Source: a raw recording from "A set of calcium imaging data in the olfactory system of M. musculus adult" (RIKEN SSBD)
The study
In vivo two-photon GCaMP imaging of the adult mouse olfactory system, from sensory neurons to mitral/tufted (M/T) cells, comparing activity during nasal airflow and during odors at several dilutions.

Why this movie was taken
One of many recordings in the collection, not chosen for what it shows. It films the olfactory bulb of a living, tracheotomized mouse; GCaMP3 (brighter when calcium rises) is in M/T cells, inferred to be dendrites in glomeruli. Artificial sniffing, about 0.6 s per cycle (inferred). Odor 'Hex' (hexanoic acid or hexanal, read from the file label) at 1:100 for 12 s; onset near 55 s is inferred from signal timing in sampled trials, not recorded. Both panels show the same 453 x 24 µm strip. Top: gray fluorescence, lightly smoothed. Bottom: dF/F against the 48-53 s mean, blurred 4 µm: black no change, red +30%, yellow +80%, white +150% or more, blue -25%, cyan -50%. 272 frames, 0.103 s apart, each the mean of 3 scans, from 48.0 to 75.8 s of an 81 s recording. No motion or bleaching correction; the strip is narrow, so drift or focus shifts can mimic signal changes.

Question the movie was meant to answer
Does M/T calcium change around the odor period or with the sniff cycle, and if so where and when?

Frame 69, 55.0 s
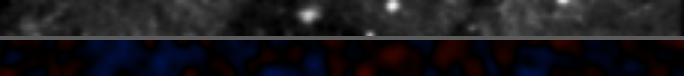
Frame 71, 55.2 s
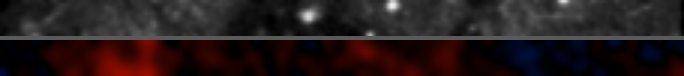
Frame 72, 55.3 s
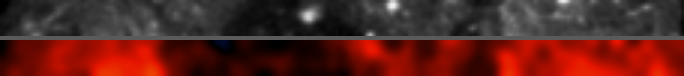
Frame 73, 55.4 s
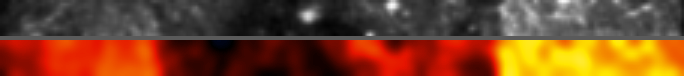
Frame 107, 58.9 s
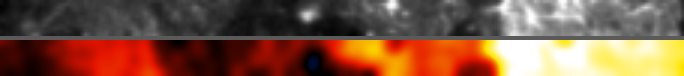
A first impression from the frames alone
Odor shifts the strongest glomerulus toward antiphase with its neighbours, and the shift outlasts the large response. Seen and measured in the notes: the two ends share one sniff phase before odor. The right then peaks about 0.1 s after the left at 56 s, 0.2 s after by 58.5 s, about 0.3 s by 62-66 s, and still alternates at 69-71 s (left high and right low at 69.1 s, reversed at 69.4 and 70.2 s). Known: M/T timing within the sniff can carry odor information. Inference: a lag that grows over many sniffs and remains once the signal is small is not simple indicator saturation. It suggests a slow process such as receptor adaptation delaying threshold, build-up of early-sniff inhibition, or slow odor clearance from the mucosa. With a 0.6 s cycle, a late right side cannot be fully told from an early left side or from a trough-locked suppression that mimics a late peak.

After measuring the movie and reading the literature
Odor pushes one bulb region's sniff rhythm late
In four of four recordings of one field of a mouse olfactory bulb, the area that responded most strongly to an odor pulsed progressively later within each artificial sniff, and after the main response had faded it pulsed almost half a cycle away from its own pre-odor rhythm, while a far-left reference area kept its timing.

What cannot be tested comes first. The files carry no airflow, odor or sensory-axon trace, all four recordings share one field and one odor, and the presumed source paper is not open. The timing is seen; the cause is not.

Before odor, both ends of this strip of olfactory bulb pulse nearly together with the 0.6 s artificial sniff. The first reader saw the right end, which responds most to odor, fall out of step. That holds in 4 of 4 recordings and in both right-hand regions.

Against a clock set before odor, the far-left region stays within about 0.05 s. The right moves later: about 0.10 s at 57-58.5 s, 0.15 s at 58.5-60 s, then a plateau near 0.20 s. After odor it steps again to 0.25-0.29 s, close to half a cycle, and stays there to the end. Clock and trend choices widen that to 0.23-0.34 s. In 3 of 4 trials this late rhythm is seen at pre-odor brightness. The inner-left region moves the other way, earlier by 0.03-0.08 s, so part of the mismatch is its doing.

The pattern is less clean than 'one region shifts'. The next region on the left moves earlier too, and a weak neighbouring patch reads late in 4 of 4 trials at low signal.

A steady bright spot excludes motion. The method returns no lag for a fixed-phase rhythm on the real slow trend. The reader's own refuting test, a saturating GCaMP model with fixed input phase, gives at most 0.03 s of growth and no lasting reversal, though some settings give a transient advance at odor offset. The model is simplified.

I favour a change of input timing: adaptation removes the early drive, and a decaying residual excitation, possibly odor retained in the nose, carries the late rhythm afterwards. At any fixed time from 70 to 74 s, trials with more residual brightness have the larger late rhythm (r 0.98-1.00, n=4), and its peaks are sharp and fast-rising. Inhibition chopping a residual drive would give the same correlation, and the sharp troughs early in odor suit it, although saturation does too. Inhibition remains the main rival.

Of papers opened, the nearest reports adaptation delays of 4-24 ms by the seventh sniff in awake mice (PMC4672005). What is left as new is the size of the delay and the near half-cycle rhythm after odor. The useful next step is the same analysis on sensory-axon and other-dilution files.

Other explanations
1. Sniff-locked inhibition building up (about 25%). For: E's in-phase component goes from about +0.07 to -0.16 while quadrature goes from about -0.13 to -0.25; sharp troughs at 56.7-62 s (peakedness about -0.17), though saturation gives the same shape. Against: sharp-peaked post-odor waveform; would have to last >7 s. Not excluded.

2. GCaMP saturation/kinetics with fixed input phase (<5%). Of 288 simplified parameter sets, 77-78 matched brightness: growth from 57.5 to 65.5 s at most 0.03 s against about 0.10 s seen. Post-odor delay at most 0.06 s at 69.5 s and 0.01 s at 72.5 s when the odor itself had no added delay. Some sets gave phase ADVANCES of up to 0.2 s at 69.5 s, near offset, vanishing by 72.5 s. With an odor input delayed by 0.2 s and lingering, the model reached 0.19 s post-odor, still below 0.25-0.29 s; this shows lingering late odor input can carry a late phase.

3. Slow-trend artefact (<2%): control gives 0.00-0.01 s.

4. Motion/focus (<2%): reference spot steady.

5. Sniff device change (<3%): A keeps phase in the same frames.

6. Two mixed dendrite populations (may combine with 1 or the main reading): phase looks uniform over E and F, but at 4 um blur; finer mixing is untested.

Could display processing have made it? Averaging 3 scans (0.103 s, about 6 samples per cycle), blur, gamma and excerpting act alike on all regions and times and cannot shift one region only. Display clipping could distort E early in odor; unclipped F gives the same.

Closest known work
Nearest opened: PMC4672005 (Sirotin et al. 2015; passages read). In awake mice, by the seventh sniff, excitatory mitral/tufted responses are delayed by a median of 4 ms (15-24 ms for sharp ones), like a weaker odor. Same: delay with repeated sampling. Left as new: about 100 ms of added growth and a near half-cycle late rhythm after odor, in calcium, in one field.
PMC7378796 (passages read): sniff-locked OSNs, mitral and tufted cells; odor-evoked phase ADVANCE of mitral cells, inhalation-linked hyperpolarization of putative tufted cells. B and C1's advance resembles this; E and F go the other way.
PMC4585128 (passages read): 30 s odor habituates glomeruli, attributed to peripheral adaptation; no sniff phase in passages read. It cites Lecoq 2009 (not opened).
PMC3027679 (passages read): nasal flow rate reshapes bulb responses. PMC9008203 (passages read): review of inhalation and exhalation signals.
Abstract openings only: PMC5719977, PMC5179112, PMC4208450, PMC3626767. Iwata 2017: not read.

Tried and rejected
- Saturation/kinetics with fixed input phase: no comparable drift or lasting reversal; first run crashed from overflow.
- Trend leakage: null control flat, injected drift followed to within about 0.03 s.
- Motion/focus and clock drift (clock error alone moves post-odor E lag by up to about 0.05 s).
- 'Left side moves early' as the whole story: true for B by 0.03-0.08 s, the minor part.
- 'Only the strongest region turns late': dropped, C2 also reads late in 4 of 4 at low SNR.
- 'Exact inversion at equal brightness in all trials': narrowed to close to half a cycle, and 3 of 4 trials for brightness.
- Onset fits (55-56.6 s): not used.
- Post-odor amplitude is larger in files 6 and 8 than in main (9) and 10; file order may not be trial order, so not interpreted.

